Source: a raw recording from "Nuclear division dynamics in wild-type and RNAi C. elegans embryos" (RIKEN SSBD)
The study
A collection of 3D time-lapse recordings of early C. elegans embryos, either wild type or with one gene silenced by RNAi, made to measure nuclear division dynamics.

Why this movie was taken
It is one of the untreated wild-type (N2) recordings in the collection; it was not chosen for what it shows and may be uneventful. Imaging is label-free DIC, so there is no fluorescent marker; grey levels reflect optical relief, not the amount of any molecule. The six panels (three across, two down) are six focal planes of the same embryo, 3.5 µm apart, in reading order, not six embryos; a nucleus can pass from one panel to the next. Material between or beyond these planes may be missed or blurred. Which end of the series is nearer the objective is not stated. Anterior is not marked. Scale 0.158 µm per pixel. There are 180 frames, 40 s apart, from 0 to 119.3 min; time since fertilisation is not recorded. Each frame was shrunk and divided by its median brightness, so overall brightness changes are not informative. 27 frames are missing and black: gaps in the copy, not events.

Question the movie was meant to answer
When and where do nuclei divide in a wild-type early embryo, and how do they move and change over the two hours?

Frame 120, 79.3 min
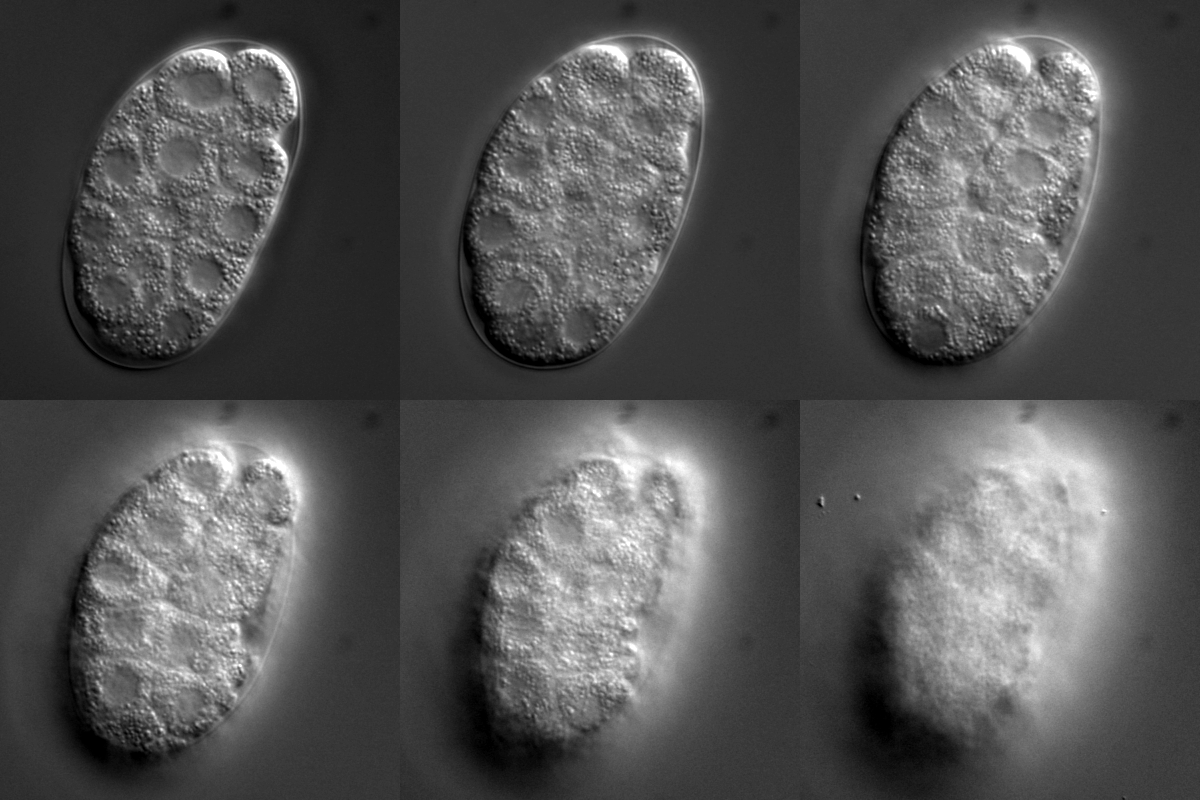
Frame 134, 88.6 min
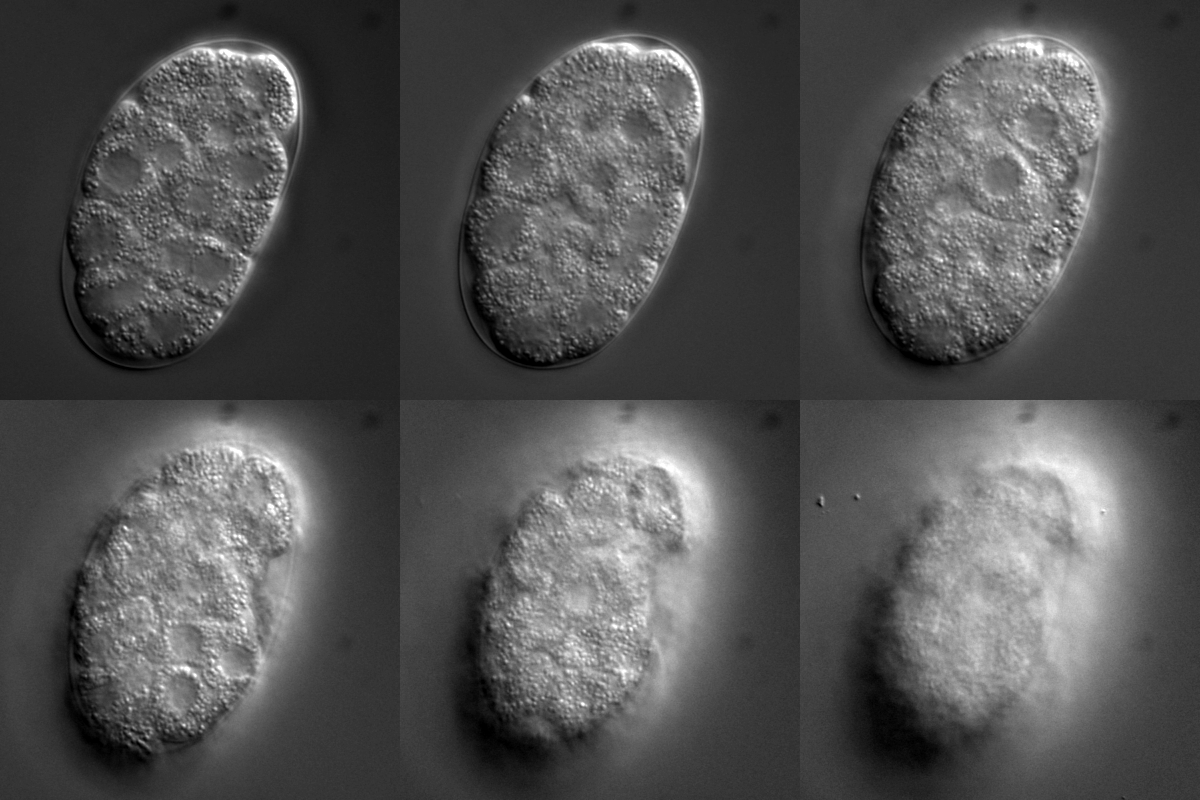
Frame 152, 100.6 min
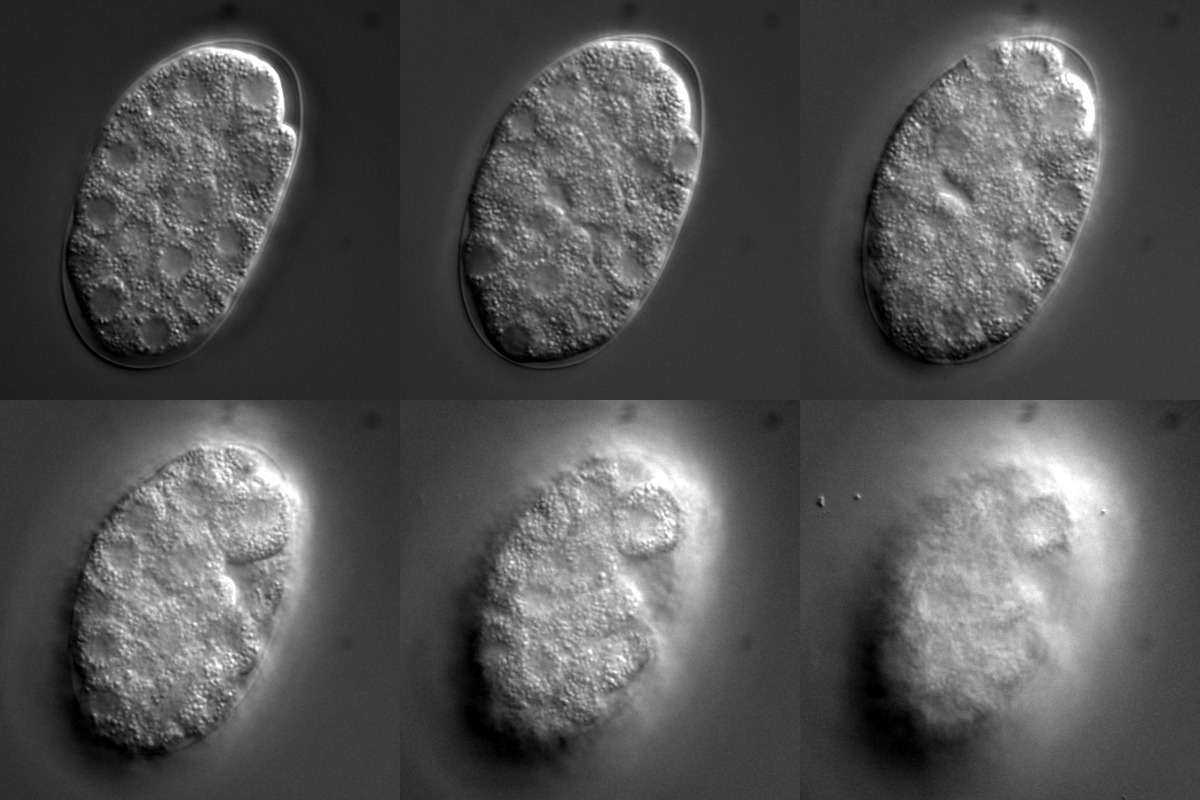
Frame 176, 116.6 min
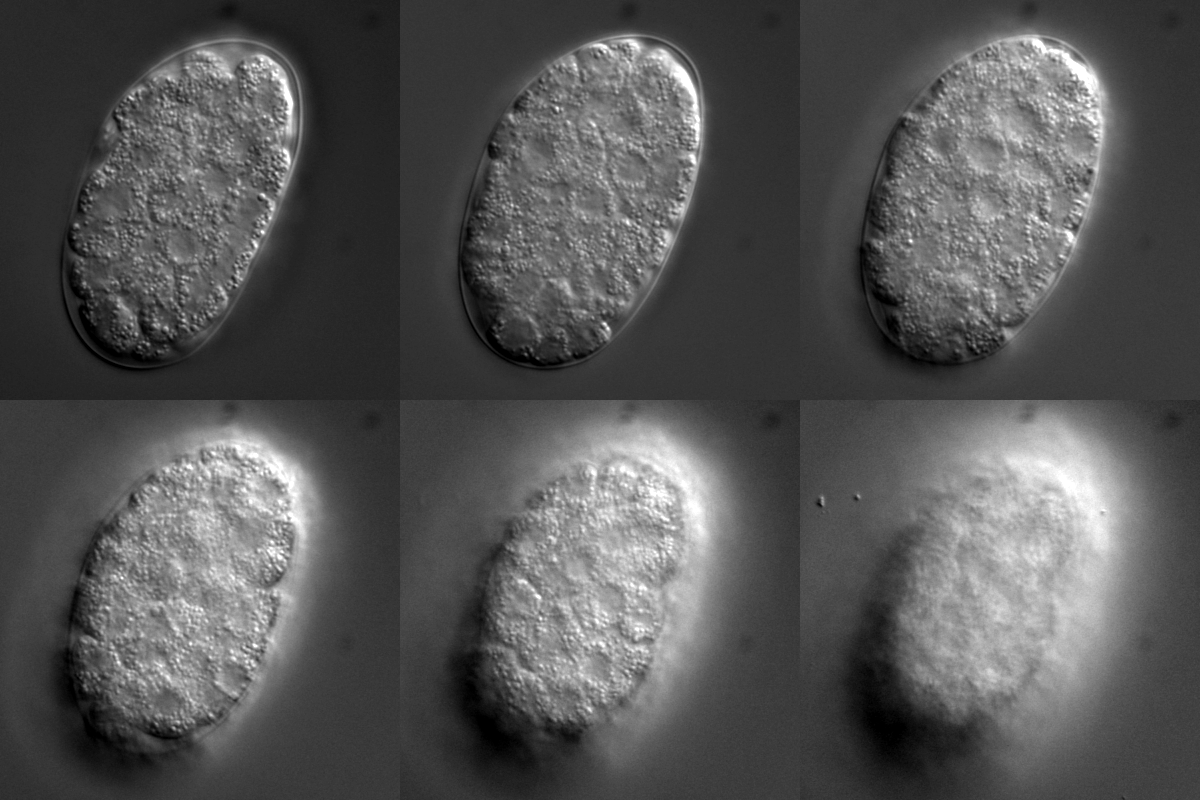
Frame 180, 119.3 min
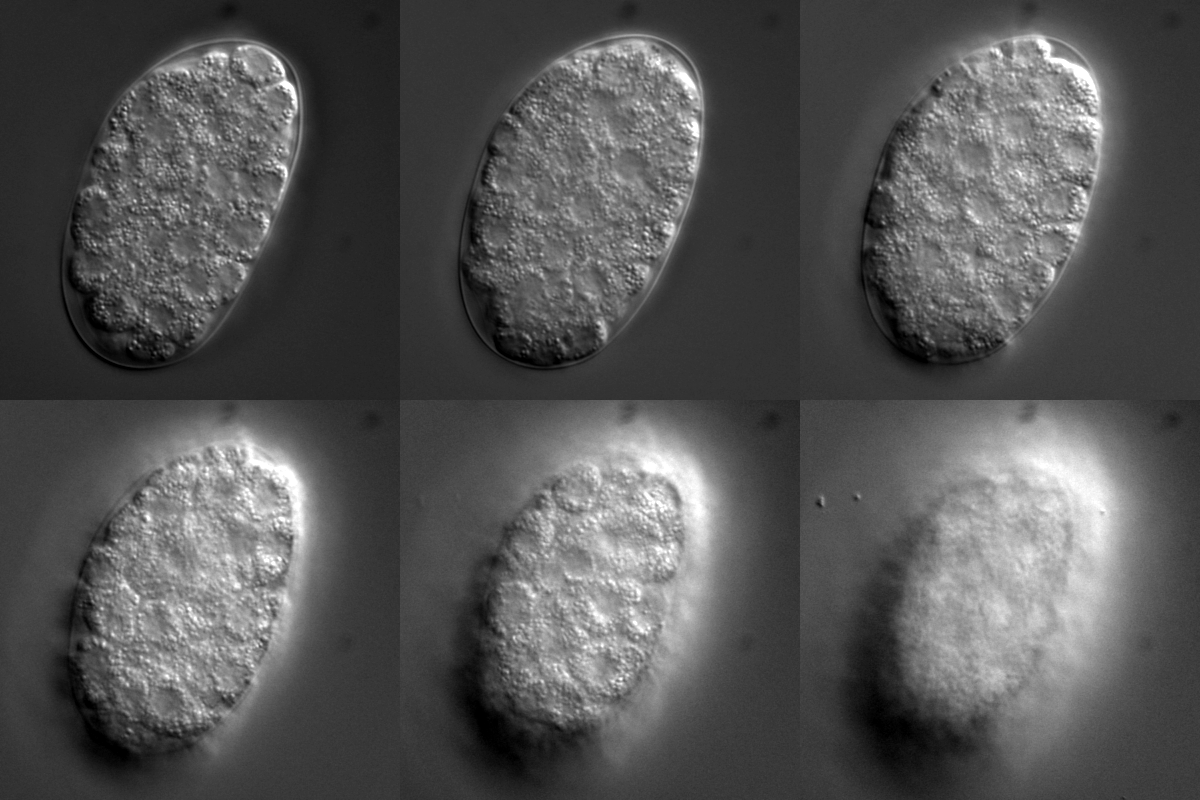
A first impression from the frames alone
Blastocoel-like cleft, ventral overhang and rounded posterior cell all resolve within about 3 min. At 102.0 min the embryo has a sharp granule-free crescent between interior cells, a deep ventral hollow and a large round posterior cell overhanging it. By 105.3 min the crescent is inconspicuous, the round cell is no longer a single sphere and the hollow is shallower. Both spaces had lasted at least 10 min. The notes treat these as separate events. Near-coincidence suggests one mechanical change: division of the posterior cell, or of Ea and Ep, could let cells fill the inner space and relax the outer overhang. Chance, or a small roll moving the cleft out of plane, could also explain it.

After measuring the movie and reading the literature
One embryo: gastrulation spaces shrink in sequence
In one normal worm embryo a pocket on the underside began to fill, then a slit between inner cells closed, then a rounded cell at the rear divided, over about six minutes; the rear cell's splitting came too late to have caused the other two, and whether they share another cause was not tested.

Cause was not tested here: there is no lineage, membrane marker or perturbation, and the sequence described comes from one embryo. Two other wild-type embryos reached this stage and neither repeats it (0 of 2).

At about 100 min this embryo appears to be gastrulating. A hollow lies on its presumed ventral side, overhung by a large rounded cell at the posterior end, and a sharp granule-free slit separates inner cells in planes 2 and 3. The first reader proposed that slit, hollow and round cell all resolve in about 3 min through one mechanical change.

The slit does close abruptly. Its plane-3 contrast climbs to 156 at frame 154 and is 107 at frame 156; plane 2 falls too. No focus or stage jump accompanies it, although frame 155 is black. Planes are 3.5 µm apart and a border is visible in planes 4-5, so displacement of a thin slit is not fully excluded; the scores in those planes are within their ordinary range and do not settle it.

The hollow's floor starts earlier, bulging about 4-5 µm between frames 151 and 153-154, while the slit is at full contrast. Plane-5 hollow area falls from 91 to 37 µm2 and then stays at 38-52 through the slit's collapse, though this measure also swings by about 30 µm2 at other times. The hollow persists to frames 160-164. The rear cell is single at frames 157-158 and two cells at frame 160, so its cytokinesis came too late to trigger the rest in this embryo.

Against a clean separation, floor and slit change within 3.3 min of each other, so a shared cause for those two remains possible. Inner nuclei beside the slit blur at about frames 148-154 and smaller ones appear by 156-158, consistent with Ea/Ep division, but identity is inferred.

Both other embryos have a hollow. In one, the rear cell divides while the hollow narrows gradually, which fits the reader's idea better than mine. In the other, a faint plane-3 edge that may be a slit vanishes by frame 145, about 5-8 min before the hollow fills. Absence of a clear slit in both is weak evidence, because the score barely separates faint slits from nuclei.

The nearest opened paper, PMC3583717, already describes Ea/Ep internalisation, a gastrulation cleft, divisions during covering and a tiny blastocoel. What remains new is the order of three events in one embryo. I rate this as ordinary gastrulation.

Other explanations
(1) Cytokinesis of the rear cell triggers both changes: contradicted in 1 of 1 embryo by order, as it is still single at f157-158. In 030203_01 its division overlaps hollow narrowing, though narrowing had begun by f145. Earlier mitotic rounding is not excluded. 0.05. (2) Inner-cell (Ea/Ep) division drives floor and slit as one cascade: timing allows it in this embryo; identity and cause untested; the two other embryos have hollows without a clear slit. 0.15. (3) The slit moved to an unsampled or deeper plane: no focus signature and loss in planes 2 and 3 together, but a boundary is visible in planes 4-5 and sampling is 3.5 µm. 0.12. (4) Copy or display artefact: one black frame, otherwise continuous. 0.02.

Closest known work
PMC3583717 (opened in part): nearest. Same: Ea/Ep internalisation, a gastrulation cleft, covering by neighbours, P4 blebbing toward the cleft, synchronous coplanar divisions with retraction and re-exposure of endoderm, a 'microscopic blastocoel'. Differs: fluorescent markers; the passages read do not time an inner slit against the hollow or a rear-cell division. Left as new: only that order, in one embryo. PMC10081768 (passages): scores Ea/Ep dividing before full internalisation as defective; no slit timing found. PMC1175842 (passages): nuclear detection in the same kind of movie. PMC10016700 (abstract only): closure of the ventral cleft at the end of gastrulation. PMC10070942 (abstract only): cell morphodynamics in 52 embryos, which could test this.

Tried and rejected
Plane-4 hollow-area mask (took in textured floor after f145); replaced by kymographs. Thresholded slit area (no difference between open and closed frames). Orientation-free score in plane 2 (peaks on nuclei or the embryo edge). Corrected on rechecking a check: I had written that no other embryo holds a high plane-3 score at one place; 030131_01 does, at f140-143 (91-102). Withdrawn: plane 4-5 scores as evidence that the slit became deeper. RNAi movies were not opened, and two of the four have over half their frames missing.
Could the copy have produced it? Per-frame median scaling cannot create a local change; frames were continuous apart from black ones. The six-plane excerpt could hide a slit moving between planes, and black f155 limits the collapse to 80 s. Kymographs average 9-13 px across, so distances are approximate.

